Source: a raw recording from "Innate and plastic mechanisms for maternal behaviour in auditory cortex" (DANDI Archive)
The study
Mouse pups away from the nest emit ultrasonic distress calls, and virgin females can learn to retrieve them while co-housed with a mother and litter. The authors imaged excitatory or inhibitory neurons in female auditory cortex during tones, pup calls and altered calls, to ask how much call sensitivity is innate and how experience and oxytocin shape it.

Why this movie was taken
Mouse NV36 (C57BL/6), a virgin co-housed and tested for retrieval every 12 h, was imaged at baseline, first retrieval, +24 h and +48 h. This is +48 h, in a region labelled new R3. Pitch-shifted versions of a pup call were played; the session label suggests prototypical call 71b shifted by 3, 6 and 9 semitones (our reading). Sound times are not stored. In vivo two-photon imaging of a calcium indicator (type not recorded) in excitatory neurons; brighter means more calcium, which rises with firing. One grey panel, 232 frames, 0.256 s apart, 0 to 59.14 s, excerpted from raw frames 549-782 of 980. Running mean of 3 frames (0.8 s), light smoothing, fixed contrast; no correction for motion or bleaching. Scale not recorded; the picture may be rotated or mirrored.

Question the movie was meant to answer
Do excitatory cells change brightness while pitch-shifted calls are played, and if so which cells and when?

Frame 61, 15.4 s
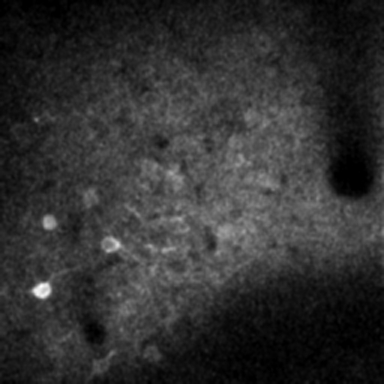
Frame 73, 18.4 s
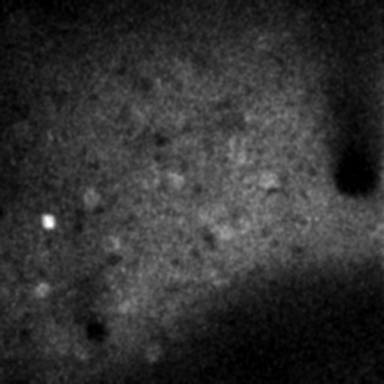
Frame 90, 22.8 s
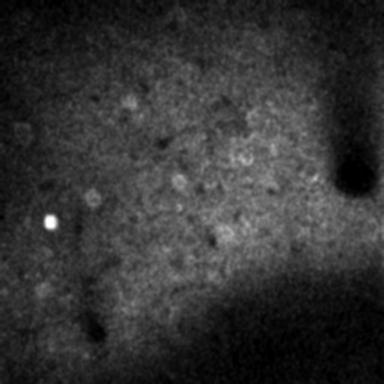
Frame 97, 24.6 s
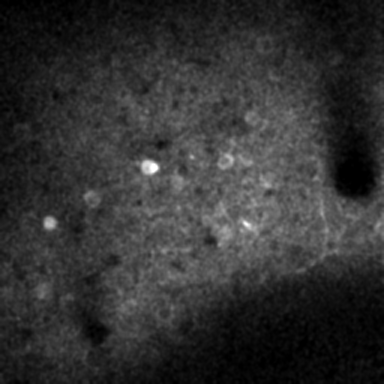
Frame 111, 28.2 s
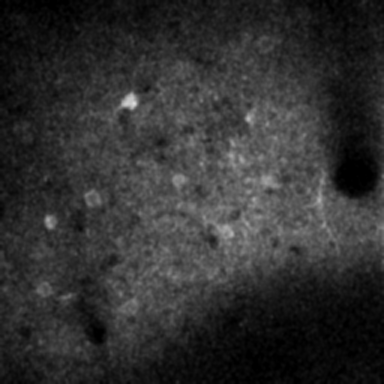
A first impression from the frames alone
A similar set of cells returns three sound cycles apart, as a repeating list of three sounds would predict. Seen: the small partner clearly fires beside the ten-second neuron on only two of its six turns, the second (about 14.3 s) and the fifth (about 45.3-45.6 s). Those same turns are followed by the two widest group events, and the process-bearing neuron is bright with its process at 15.4 s and again at 46.3 s, about 31 s later. The faint soma beyond the late joiner also becomes visible around 13.3-18.4 s and again from 43.8 s. Three cycles of 10.2 s are 30.6 s. Inference: if three pitch shifts (our reading is 3, 6 and 9 semitones) were played in a fixed order, turns 2 and 5 would be the same sound. The ten-second neuron would then be a broad responder, while its partner and the later group would be selective. Against this: there are only two repeats, the match was noticed after the fact, the lags after the ten-second onset differ (about 1.6 and 2.1 s), some members differ, and the ten-second neuron's own burst sizes do not follow a three-turn pattern.

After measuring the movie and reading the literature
Quiet neighbour joins only turns two and five
In a mouse's hearing cortex one neuron flashes about every ten seconds, apparently to repeated sounds, while its neighbour joins clearly on only two of six flashes and on none of six in a second recording, so a sound returning every third time is not shown.

What decides this, the sound log and the full 24 or so trials, could not be checked, and the one direct repeat went against a stable group. 

In auditory cortex of a virgin female mouse hearing pitch-shifted pup calls, one excitatory neuron brightens on six of six turns, 10.24 s apart. The beat is probably playback: the same cell in a second recording of the same field rises at the same raw-frame phase [14,17], and the file lengths equal whole 40-frame trials plus 20 (inference). Most other cells are not shown to follow it: 6 of 60 peak near the sound phase, 7.5 expected [19].

The first reader saw that a small adjacent soma fires clearly on two of six turns, the second and fifth. That is right: 94 and 90 units against 5-18 on the others, noise about 7, and flat on turn 1 when its neighbour is brightest [17]. The two widest events also follow these turns (8 and 11 of 60 regions) [17].

That 'a similar set returns' is not supported. The two event patterns correlate at r = -0.16, and two of eight active somata are shared [30]. One of these is weak on turn 2; the other fires as brightly again at 50-52 s, off the pattern [4].

The cause, three sounds in fixed order, is untested. Two turns of six are three apart one time in five by chance, and the match was found afterwards. The label names three shifts [3], but 24 trials also allow six of four, blocks or random order. In the same-field recording, with the focal plane matched (0.88-0.99), the partner reached at most 255 raw counts on six turns, against about 1340 here, and the process-bearing neuron 155 against 1732-2366 [30]. Another call may have been played.

Population tests are mixed. For lag 3: ranks 1, 2, 1, 4 of 15 in sound-locked subsets [19], and 6 of 10 two-turn regions after merging duplicates, 0 of 4 in the tempo control [27]. Against: pooled p 0.05, or 0.09 without this movie; z = 0 in one pitch-shift movie; the tempo control's z is larger than this movie's; similar values at neighbouring phases [27]; p = 0.40 here with all 60 regions [19].

The averaging cannot have made the partner's peaks [30], but an excerpt holding two repeats can easily suggest a three-turn rule.

The nearest paper opened, PMC12685297, reports differing ensembles on repeats of one sound [24]; selective neighbours are also known [25,29]. What remains new is one cell on two turns. The source paper could not be opened [10]. I give a fixed list about 25%, a selective partner with another order 20%, and coincidence of sparse responses with ongoing activity 55%.

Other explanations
1. Fixed list of three sounds, partner selective for one (about 25%). For: partner on 2 of 6; file label names three shifts [3]; 980 = 24 x 40 + 20 and 24 divides by three (and by four; inference). Lag-3 pairing ranked 1, 2, 1, 4 of 15 in the four pitch-shift movies (60 ROIs, sound-locked subset), p = 0.58 in the tempo movie [19]. After merging duplicates, 6 of 10 two-turn ROIs have gap 3 (20% expected) against 0 of 4 in the tempo movie [27]. The partner's best autocorrelation lag is 121 frames (0.89) and the population without the ten-second cell also peaks at 120, but at only 0.07 [30]. Against: several of the 10 ROIs are near noise and four share two turn pairs, so they are not independent; pooled p is 0.05, and 0.09 without the main movie; one pitch-shift movie gives z = 0; the tempo control (z = 1.46) exceeds the main movie (1.00); the effect is as large at neighbouring phases [27]; using all 60 ROIs in the main movie p = 0.40 and lag 5 exceeds lag 3 [19]; leaving out the partner drops the main movie's rank from 2 to 4 of 15 [23]. The ten-second cell has no three-turn pattern, and the partner is silent in the same-field recording.
2. Random, blocked or other order, with the partner selective and turns 2 and 5 happening to share a sound (about 20%): not separable without the log. In blocks the two turns could be different sounds.
3. Spill, motion or focus change: rejected for the partner [1,17,30].

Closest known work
Nearest: PMC12685297 (opened, passages [24]): mouse auditory cortex two-photon; repeats of one sound recruit differing ensembles with high trial-to-trial variability. Same: a reliable cell among changing companions. Differs: pure tones, logged and randomised. Left as new: only this one partner cell's two clean responses.
PMC11538960 (opened, passages [25]): layer 2/3 cells mostly selective for one stimulus. Same: selective cells; differs: young mice, logged stimuli.
PMC5830453 (opened, passages [29]): sparse responses that vary between neighbours, and similar responses to different pup calls. Differs: anaesthetised targeted patch recording.
PMC4697675 (opened [28]): local activity falls into few states grouping sounds. Same idea as a returning set; differs: a meeting abstract with a model and no pup calls.
PMC8387235 (opened, passages [15]): co-housed virgins; photometry and spiking, not this.

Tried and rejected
- Averaging and excerpting: the 3-frame running mean cannot create the partner's two peaks (they survive a further 5-frame mean [30]), but it blurs onsets. The 59 s excerpt leaves only two repeats, so it could well create an apparent three-turn rule. It is a single plane; no projection was used. The other recording's 5-frame mean does not explain the silence [30].
- Spill, motion, splices, focus: rejected [1,17,30].
- Weak partner rise in the second recording, 23-24 units on its second turn (raw 762) [17]: not on the turns predicted by continuing the main movie's count (722, 842).
- Lag-3 tests in three versions [19,23,27]: gap-3 share 11 of 23 before merging duplicates in the pitch-shift movies [23], 6 of 10 after [27]. My first report said 5 of 10; that was a miscount. These are exploratory choices, not one planned test.
- Lag 4: not generally elevated (-0.07, -0.36, -0.38, -0.16 in the sound-locked subsets) [19].
- Number of sound-phase cells: not above chance in the main movie (6 of 60, 7.5 expected) [19], so most cells here are not shown to be sound-driven.

